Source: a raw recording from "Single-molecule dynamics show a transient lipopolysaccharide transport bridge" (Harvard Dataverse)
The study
The authors label one subunit of the LPS transport machine (LptA, B, C, D or E) in bacteria (inferred to be live Escherichia coli) and film single molecules by TIRF, which lights only the cell side next to the coverslip. By general knowledge, these proteins carry LPS from the inner to the outer membrane.

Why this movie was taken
It is one of several recordings of labelled LptB with an arabinose-inducible LptC-LptA fusion protein, induced here (concentration unknown); uninduced controls exist. Strain LT116 is inferred (file name says LT16), as is the labelled subunit. Yellow to white: LptB, the cytoplasmic ATPase of the inner-membrane complex (tag and dye unknown). Blue: cell bodies from one inverted phase-contrast still taken about 13 s earlier, repeated in every frame and possibly offset. No stimulus during filming. 150 frames, 0.10 s apart, the first 15.2 s of a 41 s recording; spot-rich 30.7 µm crop, 0.080 µm per pixel. Smoothed, background subtracted, fixed contrast, no bleach or drift correction. Spots may vanish by bleaching, blinking or leaving the lit zone; some may be dye on the glass. Brightness and spot counts are not comparable between movies.

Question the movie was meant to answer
How do individual LptB spots behave over time (position, movement, persistence) in cells induced to make the LptC-LptA fusion?

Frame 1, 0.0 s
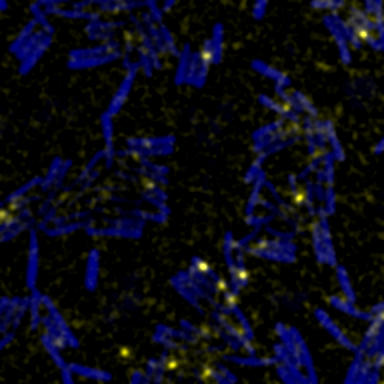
LptB is the motor of the LPS export line. In E. coli, two LptB subunits sit on the cytoplasmic face of the inner membrane beneath LptF and LptG. Their cycle of ATP binding and hydrolysis drives LPS out of the membrane; work on LptB mutants suggests that binding gives the push and hydrolysis resets the transporter (PMC6703430). LPS then passes to LptC, along periplasmic LptA, and to LptD/E in the outer membrane. LptB touches neither the periplasm nor the outer membrane, so its motion reports on its partners: a complex bridged to the outer membrane should move little, as inner-membrane TolA does once a colicin ties it to outer-membrane proteins (PMC5852019). An unbridged one should drift in the inner membrane, and free cytoplasmic LptB should blur away within one exposure. An induced LptC-LptA fusion could alter how often bridges form or how long they last; which way is what the tracking must show.

At the start, the rod-shaped cells lie in packed microcolonies and end-to-end chains. Roughly fifteen compact LptB spots stand out, and most cells show none, so visible labelled molecules are sparse enough to follow singly. Several on or beside cells are round and sharp, which suggests little movement during the exposure; fainter, broader signals could be moving or deeper molecules. At least one bright spot lies clear of any cell and is probably dye on the glass, a reminder that immobility alone does not prove bridging. One frame cannot yet show persistence.

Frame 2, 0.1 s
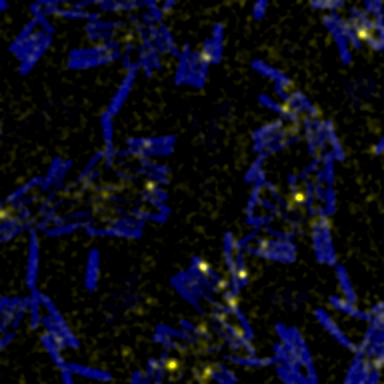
Over this first 0.1 s, most of the bright LptB molecules stay put, as expected if the inner-membrane complex is held by a partner, although an immobile molecule on the glass would look the same. The spots at the tip of the central cell cluster and among the right-hand cells keep both place and brightness, so the field has not visibly drifted.

Against that steady reference, one LptB spot farther along the cluster's outer edge steps roughly a quarter of a micrometre along a neighbouring rod. This is more like membrane diffusion of an unbridged complex than a fixed bridge, but a single step cannot establish free diffusion, and an overlapping molecule could shift its apparent centre.

The bright spot clear of any cell has almost gone. Bleaching, blinking or leaving the glass could each explain this, so disappearance cannot by itself be read as bridge release. Some cell-associated spots also dim in place.

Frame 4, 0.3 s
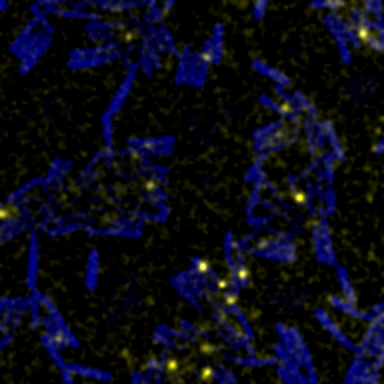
Under the same bright label, LptB shows two behaviours: most prominent molecules stay anchored while one is loosely mobile. The spots at the tip of the central cluster, on the neighbouring rod and among the right-hand cells hold position over another 0.2 s, as expected of bridged complexes, though too briefly to measure a bridge's lifetime or exclude dye on the glass.

The LptB spot at the rod junction on the cluster's outer edge barely moves at first, then shifts about 0.2 µm. That stop-and-go is compatible with an inner-membrane complex that is hindered or briefly held, but ordinary diffusion also gives small and large steps.

Its neighbour brightens and sharpens without moving, so that molecule probably blinked or came into better view. Farther along, one spot fades almost completely. In the lower group another fades while a spot strengthens nearby; both were visible together midway, so this is not simply one molecule relocating.

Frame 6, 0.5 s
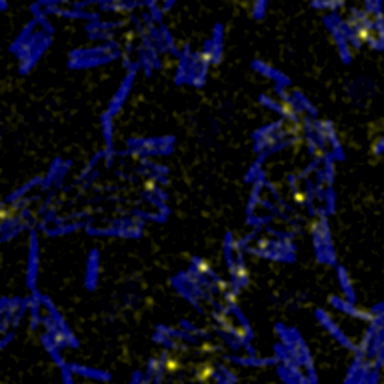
LptB keeps the same split: most molecules are held, while the loosely mobile one pauses, then moves again. The complex at the rod junction on the central cluster's outer edge scarcely shifts for 0.1 s, then steps about a quarter of a micrometre back along the cluster edge, while the tip molecule and those among the right-hand cells barely move. Repeated small and large steps in one place suggest an inner-membrane complex that is free or only briefly held, perhaps never bridged in this window. They do not yet show a bridge forming and breaking.

The neighbour that brightened earlier now dims sharply in place and stays dim, which favours fluctuating dye emission over movement.

Farther along the edge, near where a spot faded earlier, one emerges faintly and then brightens beside a rod. This could be the same LptB after a dark interval, or another molecule slowing or entering the lit zone. Such returns mean that loss of signal would underestimate how long LptB stays held.

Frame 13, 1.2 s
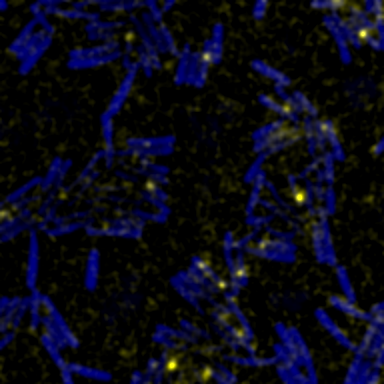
The LptB complex that had been stepping along the cluster's outer edge is now confined, staying at the rod junction within about 0.2 µm until 1.1 s and almost vanishing at 1.2 s. This weakens the idea that it is never held. It may have engaged a bridge or been trapped where two rods meet, and its dip at 0.8 s followed by recovery at the same place means the final loss need not be release.

Its neighbour, dim at 0.5 s, is sharp again at the same spot, and the molecule farther along the edge fades and returns beside its rod. Coming back to one place favours blinking of held LptB over diffusion away.

The cluster-tip signal elongates along the cell edge at 0.8-1.0 s, then is round again and less than half as bright by 1.2 s, with its centre only about 0.1-0.2 µm away. Two overlapping molecules, one of which goes dark, fit this better than one molecule working loose. One lower-group spot disappears after 0.7 s and does not return, while the bright right-hand one stays fixed.

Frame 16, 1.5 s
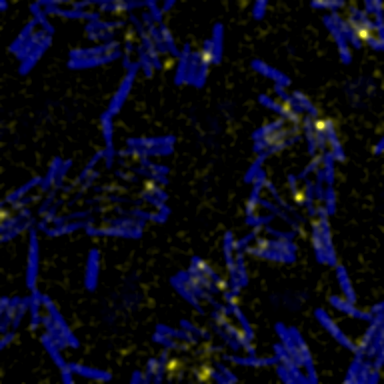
At the top of the right-hand colony, one LptB signal changes from dim and broad to bright and compact while its centre shifts roughly 0.4 µm by 1.4 s; over the next 0.1 s it moves only about 0.1 µm. A mobile inner-membrane complex may have slowed or been captured by a bridge. Because the spot also brightens strongly, a second molecule lighting up beside a dim one fits equally well. The fixed molecule lower in this colony rules out field drift as the cause.

At the rod junction on the central cluster's outer edge, where LptB nearly vanished at 1.2 s, a compact spot is back in almost the same place at 1.5 s. This supports a dark interval in a confined molecule over release, though a new arrival is possible. A molecule on a nearby rod, steady through 1.4 s, is lost within one frame. The nearest newly bright spot is the returned one, over 2 µm away, an implausible step for a membrane complex, so bleaching or blinking is likelier.

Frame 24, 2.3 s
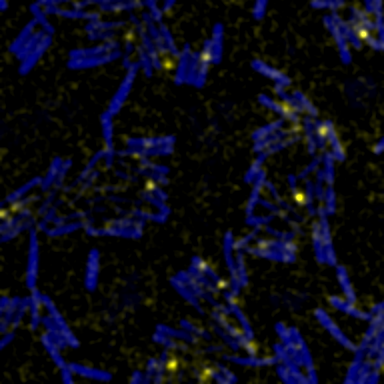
At the top of the right-hand colony, the bright LptB signal now looks more like a loosely held complex with two labels, or two overlapping molecules, than one complex simply captured. It stays intense to 1.7 s, and its centre steps about 0.3 µm by 1.6 s while still at full brightness, so the bright emitter itself was not rigidly fixed. By 1.8 s the signal falls to roughly half as its centre shifts another 0.3 µm; the dimmer remainder stays within about 0.2 µm through 2.3 s. One emitter bleaching or going dark beside another explains the drop and shift, although a single molecule moving out of the best-lit zone is possible. This weakens the capture reading at 1.5 s. The unmoved bright molecule lower in the colony excludes drift.

Along the central cluster's outer edge, LptB at the rod junctions flickers but holds position, as expected of confined complexes. Inside the cluster a second LptB lights up from 1.6 s and then keeps its place. Farther along, a spot appears at 2.3 s more than 1 µm from the one bright at 2.2 s, with weak signal left behind. That is too far for a membrane complex in 0.1 s, so a different molecule probably became visible.

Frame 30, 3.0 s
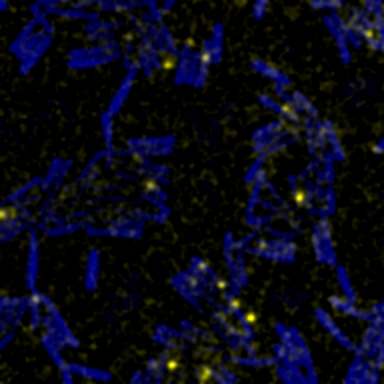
In the small upper-right group, one LptB leaves a site it has held since the start. It kept its place to within about 0.03 µm until 2.7 s, then moves in successive small steps while staying compact, ending about 0.5 µm away and dimmer at 3.0 s. Release from a bridge into hindered membrane diffusion is a reasonable reading, although a second molecule taking over could look similar.

Most other LptB stays held while its label flickers, though flicker alone does not show bridging. At the rod junction on the central cluster's outer edge, the signal nearly vanishes at 2.6 s and recovers from 2.7 s within about 0.2 µm.

A very bright, compact spot appears just outside a rod nearby at 3.0 s. It was all but absent at 2.9 s, and the junction molecule, over 1.5 µm away, is still there, so this is a new emitter. Loose dye landing on the glass or blinking on is likely, although the cell outline may be offset.

At the top of the right-hand colony, the dimmer molecule I called persistent fades almost in place by 2.7 s, and only a trace is visible there at 3.0 s. That fits a dark state as well as bleaching.

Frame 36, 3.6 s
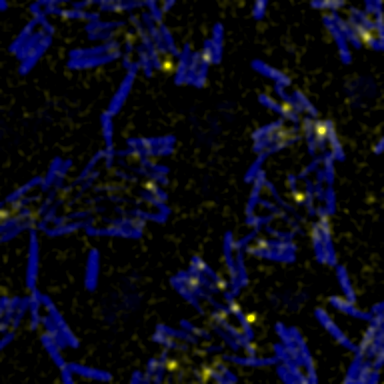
LptB appears at one site on the upper outer edge of the right-hand colony and stays there, as expected of a complex held at a bridge. Faint, unsteady signal at 3.1-3.3 s, at the place where a dimmer molecule faded earlier, turns sharp and intense by 3.4 s and persists to 3.6 s, with its centre moving no more than about 0.2 µm. A molecule in transit is unlikely; a held complex emerging from dimness or a second emitter lighting up nearby fits better, though trapping of a moving LptB is possible.

At the central cluster's rod junction, LptB dims at 3.3 s, brightens again and creeps along the rod in small steps, about 0.4 µm between 3.2 and 3.6 s. My confinement limit of 0.2 µm was therefore too tight: this complex is diffusing slowly or only briefly held. The neighbouring newcomer outside the rod remains bright and motionless, consistent with dye on glass, and rules out field drift.

In the upper-right group, LptB is bright again but does not return to its old site. It jumps up to about 0.3 µm between frames within a patch roughly 0.4 µm across, which supports loss of a firm hold into confined movement.

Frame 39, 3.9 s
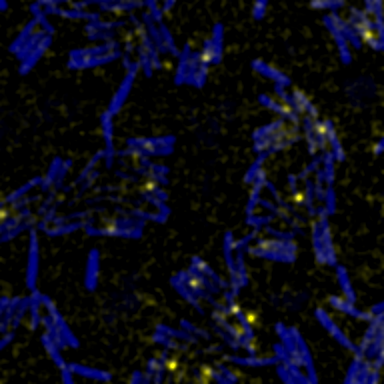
LptB at several sites stays held and its label goes dark in place, so losing sight of a molecule again does not mean losing a bridge. The complex on the upper outer edge of the right-hand colony remains intense through 3.8 s, then drops sharply at 3.9 s with its centre moved only about 0.1 µm. A partial drop without displacement suggests blinking, or bleaching of one of two overlapping emitters, rather than release. The bright emitter beside the upper cells also dims in place. On the central cluster's edge, one LptB vanishes by 3.7 s and stays dark; the rod-junction molecule brightens then, but it was already visible about 2 µm away, so this is not a move.

LptB in the short rods below the right-hand colony looks looser: a compact signal broadens along the cell at 3.8 s and is dimmer and diffuse by 3.9 s. That could be membrane diffusion during the exposure, or two unresolved molecules.

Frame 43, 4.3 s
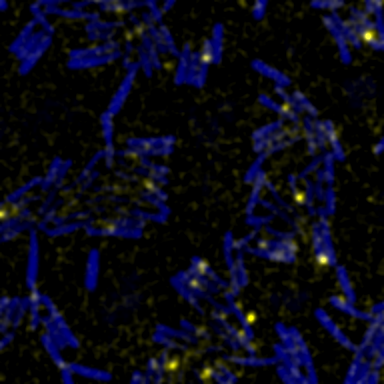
LptB at the rod junction beside the presumed glass-bound dye keeps travelling and then goes dim. It stays bright to 4.0 s, shifts about 0.2 µm by 4.1 s, and is then about 0.6 µm from where it sat at 2.3 s, before falling to a faint signal by 4.2 s that lingers near the new place. Slow diffusion of an inner-membrane complex, with blinking of its label, fits better than escape, though a dim second emitter left behind is possible. The steady glass-like emitter excludes drift.

At the lower end of the right-hand colony, LptB appears faintly near a cell end at 4.0 s, flickers within about 0.2 µm, and becomes intense at 4.3 s. No approach is visible, so a held complex brightening is likelier than a capture. At this colony's upper outer edge, LptB dims, returns in place, then nearly vanishes.

In the short rods below, a compact LptB stays put while broad signal appears over 1 µm away at 4.3 s. These are probably separate molecules, which weakens my single-molecule diffusion reading at 3.9 s.

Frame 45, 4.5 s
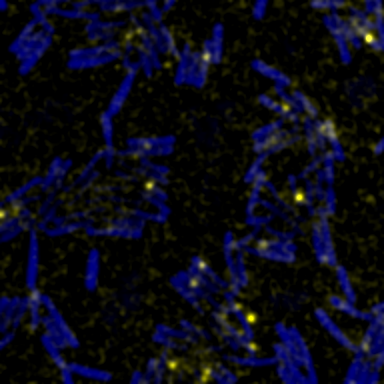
LptB keeps its positions while its label changes brightness, so most visible complexes still look held, with no clear release or capture here. At the lower end of the right-hand colony, the molecule that had just become intense drops sharply by 4.4 s and fades further by 4.5 s, within about 0.2 µm of its site. That burst lasted only about one frame, so it looks like a bright episode of a confined emitter, or a second dye that quickly went dark, rather than a bridge forming and breaking.

At the rod junction, LptB nearly fades at 4.4 s and returns at 4.5 s close to the same place, supporting blinking over escape. Near the end of that rod a compact spot brightens at 4.5 s at the site where one first showed at 2.3 s and has flickered faintly since. It is therefore probably the same confined molecule emerging from dimness, not a new arrival; the neighbour over 1 µm away is still faintly visible.

At the edge of the large left-hand colony, LptB sharpens and brightens over both frames without moving, as expected of a held complex emerging from dimness.

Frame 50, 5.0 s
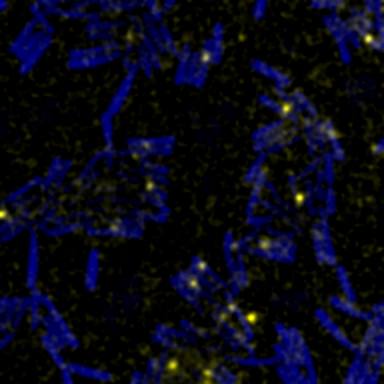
The LptB complex at the central cluster's rod junction again drifts, now back across the junction, although a handover between two molecules could look similar. It sits nearly still to 4.6 s, shifts in small steps to a net displacement of about 0.5 µm by 5.0 s, and stays compact, brightest around 4.8 s. The presumed glass-bound dye beside it barely moves, so this is not field drift. Slow, intermittent travel fits an inner-membrane complex that is hindered or only briefly bridged.

Elsewhere LptB flickers in place. The fixed molecule in the right-hand colony dims slightly at 4.7 s and recovers at 4.8 s at the same site, and the one above it dips, then brightens by 5.0 s, both better explained by dye behaviour than by unbinding and rebinding. The large left-hand colony's edge molecule fades without moving. The spot at the rod end fades from its bright frame but keeps flickering faintly in place, and a one-frame flash clear of any cell is probably stray dye.

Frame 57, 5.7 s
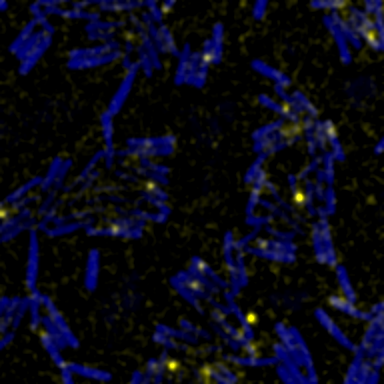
The drifting LptB complex at the central cluster's rod junction slows for 0.2 s, steps again and is lost from view. It brightens at 5.1 s, barely moves to 5.2 s, then shifts about 0.25 µm by 5.3 s and is gone at 5.4 s without visible departure. Over its 5.3 s in view its mean squared displacement grows steadily with time, equivalent to roughly 0.03 µm²/s, while that of the fixed molecules stays flat. So it was moving, slowly, for most of its life rather than tied to one site. Bleaching or a dark state is likelier than escape for its loss, although fast escape or leaving the lit zone is not excluded. The short-lived spot near the rod's lower end at 5.6 s lies almost 4 µm away, too far for a membrane complex.

Near the top of the right-hand colony, LptB dims at 5.1-5.2 s, recovers at 5.3 s and flickers again, always within about 0.1 µm. This looks like a held complex with an unsteady label. The two molecules at the cluster tip also keep their places. In the upper-right group, LptB is bright through 5.6 s, then dims with a shift of about 0.2 µm by 5.7 s, in keeping with its confined movement.

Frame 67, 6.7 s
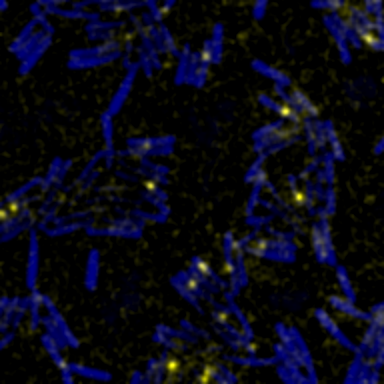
Near the top of the right-hand colony, an LptB complex that had been firmly held comes loose. For almost 6 s it stayed within about 0.04 µm of one site; from 5.9 s it brightens, and from about 6.1 s it glides away in small steps, reaching some 0.5 µm by 6.5 s, then swings most of the way back by 6.7 s. A bridge letting go would produce this, but a second, brighter molecule passing over the first could too.

The emitter just outside the central rod blinks. It is sharp through 6.0 s, almost dark at 6.2 s, back at the same point at 6.4-6.5 s, then nearly lost at 6.7 s. This supports an immobile dye, probably on glass, and shows that returning in place is no proof of bridging.

At 6.7 s a compact LptB signal appears inside the cluster, over 2 µm from that emitter, so it is not the emitter moving. Weak signal had flickered at this site before, so a confined molecule brightening is likeliest.

On the thin rod above, LptB emerges faintly at 6.2 s and stays within about 0.2 µm through 6.7 s. The two cluster-tip molecules also stay put. The lower-edge molecule in the large left-hand colony fades without visible travel.

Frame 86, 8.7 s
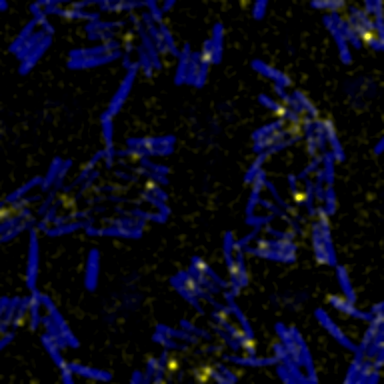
Two LptB complexes move and then hold, as if inner-membrane complexes slip and are caught again. Near the top of the right-hand colony, the loosened LptB settles by 7.1 s about 0.45 µm from its original site, then stays within about 0.04 µm, dimming at 7.8 s and recovering; nothing remains at the first site. On the thin rod above the central cluster, LptB moves about 0.5 µm between 6.7 and 7.0 s, then stays within roughly 0.2 µm until 8.7 s, so my "held" reading at 6.7 s was premature. Capture by a bridge fits both, but so does one emitter going dark beside another. The unmoved molecule lower in this colony excludes drift. In the upper-right group, LptB keeps roaming a patch about 0.5 µm across.

At the central rod's lower end, LptB brightens from 6.8 s and remains within about 0.4 µm, so this site now shows more than brief flashes; a second spot beside it becomes visible from about 7.7 s. The presumed glass dye beside that rod stays dark through 8.7 s, probably bleached. At the outer end of the left-hand colony, a second LptB signal beside the steady one flares only at 6.7 s and is gone in the next frame, a flicker rather than a lasting molecule.

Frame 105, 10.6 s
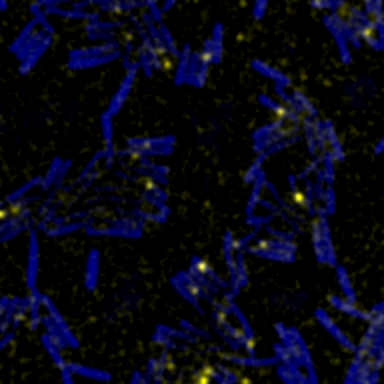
Most visible LptB is still held after more than 10 s. The molecule in the right-hand colony has not left its site, a persistence that fits a long-lived bridge but equally an immobile dye. In the lower group, the brightest LptB, which had kept its place since the start, drops away without moving at about 9.3 s, leaving only faint signal; bleaching explains this better than release.

At the central cluster's tip, the two neighbours behave differently. The inner LptB fades at 9.1 s, is back within 0.1 s and by 9.5 s sits about 0.4 µm from its earlier place, where it holds for the next second. That could be a slip of an inner-membrane complex and recapture, or a second emitter replacing the first. The outer one stretches, shifting about 0.2 µm at 10.0-10.3 s, then returns to its former size and place, as expected if a second dye briefly lit beside a held molecule.

On the thin rod, LptB is missing at 9.3-9.8 s and back almost in place at 9.9-10.0 s, then fades again. A separate spot about 2 µm up the rod is visible at the same time, so neither is a move of the other. In the upper-right group, LptB is dark at about 9.5-10.1 s and returns within about 0.5 µm. A bright spot off any cell at 10.2-10.5 s is probably stray dye.

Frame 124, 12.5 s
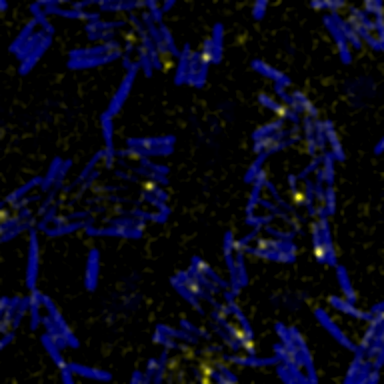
LptB remains mostly held, and one newly visible complex at the lower end of the right-hand colony is confined from the moment it lights up, though not rigidly. It is missing at 11.2 s, clear by 11.6 s, and stays within about 0.3 µm until 12.5 s, wandering several times more than the colony's fixed molecule does. A faint signal near the other end of these cells at 10.9 s lay about 2 µm away, with no track between them, so it is weak evidence for capture; a confined molecule leaving a dark state fits better.

Near the central rod's lower end, LptB brightens in place from 10.6 to 11.9 s beside a steady neighbour about 1.2 µm off, while another farther up fades without travel.

At the cluster tip, the outer signal stretches at 10.9-11.2 s, then is round and dimmer by 11.6 s in its old place, which strengthens the overlapping-dye reading. In the upper-right group, LptB dims, returns in place at 11.6 s and is lost by 12.5 s, so its label blinks. The right-hand colony's fixed molecule still has not moved.

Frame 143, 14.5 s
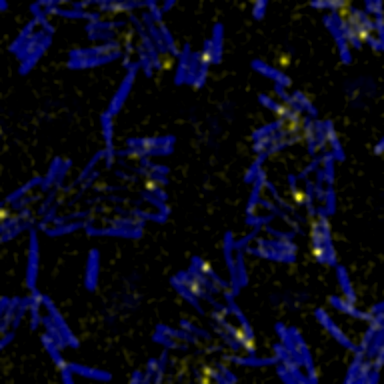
LptB shows both firm holding and loose confinement. The fixed molecule in the right-hand colony dims at 13.5 s and recovers in place. Its lower-end neighbour does not stay put: while bright throughout, it shifts about 0.45 µm by 13.6 s and is back by 14.0 s. An inner-membrane complex moving in a small domain, or on a loose tether, fits this better than a rigid bridge.

At the cluster tip, the outer signal, stretched along the cell edge before, jumps about 0.35 µm at 13.3 s and then stays compact at the new place. Its earlier length suggests two neighbouring molecules, of which one went dark. The inner one holds.

Near the top of the right-hand colony, LptB appears faintly at 12.9 s, is intense at 13.1-13.4 s, dims by 13.5 s and is gone by 13.9 s. Faint signal returns within about 0.5 µm at 14.5 s. Brief capture then loosening is possible, but a bright episode of a confined molecule is at least as likely. A steady neighbour over 1.5 µm away stayed visible, so it was not the source.

The upper-right LptB lights up again around 13.1 s, moves in small steps about 0.4-0.6 µm by 13.8 s, then holds at the very site occupied until 2.7 s, as if recaptured there, though a molecule that stayed at that site and blinked could look alike. A spot clear of cells also holds still from 13.1 s onward, so presumed glass dye can match the stillness of a bridge.

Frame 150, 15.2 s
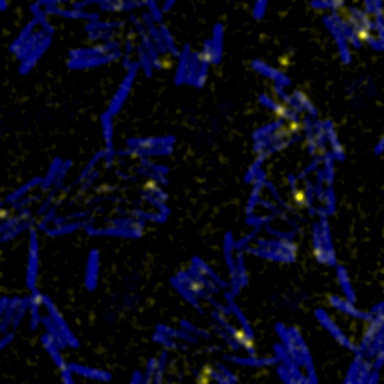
LptB ends as it began, mostly held, with one possible capture. Near the top of the right-hand colony, faint, broad signal sharpens about 0.3 µm away at 15.0 s and stays compact there through 15.2 s. A mobile inner-membrane complex could have been caught, but a held emitter brightening over a dim one looks the same, and 0.2 s is too short to decide.

In the upper-right group, LptB flares at 14.7-14.9 s with its centre shifted about 0.4 µm, then the former spot is seen again in its place. A second dye lighting briefly beside a held molecule explains this best, and shows that more than one emitter can light up here. The outer molecule at the cluster tip, bright to 14.8 s, is lost at 14.9 s apart from a faint flicker, and the right-hand colony's lower-end molecule is bright until 15.1 s, then drops in place; both suggest bleaching or blinking rather than release.

The pair at the central rod's lower end and the colony's fixed molecule have not moved. Persistent LptB thus fits long-lived bridges, but dye loss, stray dye and the missing uninduced comparison leave the fusion's effect open.

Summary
LptB powers LPS export from the cytoplasmic face of the inner membrane, so its mobility reports on its partners. A complex bridged to the outer membrane should hardly move, as TolA does when tied across the envelope (PMC5852019), while an unbridged one should drift. Most prominent LptB spots here were held: those on the small upper cell group and at the left-hand colony's edge kept their sites to within about 0.03-0.04 µm from 0.0 to 15.2 s, close to the limit of localisation. The fixed molecule in the right-hand colony did the same, but it lies at the tip of a faint cell and could be dye on glass. A minority moved. LptB at the central cluster's rod junction travelled back and forth over about 0.8 µm until lost at 5.4 s, at roughly 0.03 µm²/s. Others roamed patches about 0.5 µm across: the upper-right molecule after 2.7 s and the right-hand colony's lower-end molecule from 11.5 s. Near the top of that colony, LptB was held for almost 6 s, wandered at 6.1-7.0 s, then held about 0.45 µm away to the end. Many molecules darkened and returned in place, which favours blinking over release. Emitters clear of cells also held still, so stillness alone cannot prove bridging.

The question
Partly answered. Individual LptB spots mostly keep their positions to within about 0.1 µm, flicker, and persist from a few frames to the whole 15.2 s. A few diffuse slowly in small domains (rod junction 0.1-5.3 s, upper-right group 2.7-9 s, lower end 11.5-15.1 s). The best candidates for release are at 2.7-3.0 s (upper-right) and 6.1-6.5 s (top of the right-hand colony), and for recapture at 7.0-7.1 and 13.8 s at the same places; overlapping or replaced emitters are not excluded. Bridge lifetimes cannot be read from spot lifetimes, because the label blinks and bleaches. Whether the fusion changed LptB's behaviour is not settled. In three induced recordings 73-75% of tracked cell-associated spots were held, against 55% and 67% in two uninduced ones, but the uncertainty ranges overlap and scoring by time tracked reverses the order.

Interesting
1. The upper-right LptB holds one site to 2.7 s, roams a patch reaching about 0.5 µm away through many intermediate positions, blinks, and is held at the first site again from 13.8 s. This could be one complex released and recaptured at the same docking site, or a second molecule taking over. Confidence is low to moderate, since a second emitter did flare there at 14.7 s. Two-colour imaging with LptD, and filming fixed cells, would test it.

2. At the right-hand colony's upper edge, two bright episodes (1.4-1.7 and 3.4-3.8 s) each fall to about half brightness. LptB works as a dimer (PMC6744409), so two labels in one complex could darken separately. Confidence is low, since one dye can also fluctuate and neighbours overlap. Unsmoothed step-counting, with a one-label-per-complex control, would help.

3. The moving LptB stays within domains about 0.5-0.8 µm across instead of crossing the cell. Other inner-membrane proteins such as TonB are also confined, to a radius of about 0.27 µm (PMC5147803), so this need not mean brief or failed bridging. Confidence is low. Tracking with bridge-defective or ATPase-dead mutants, and more induced and uninduced cells, would test this.

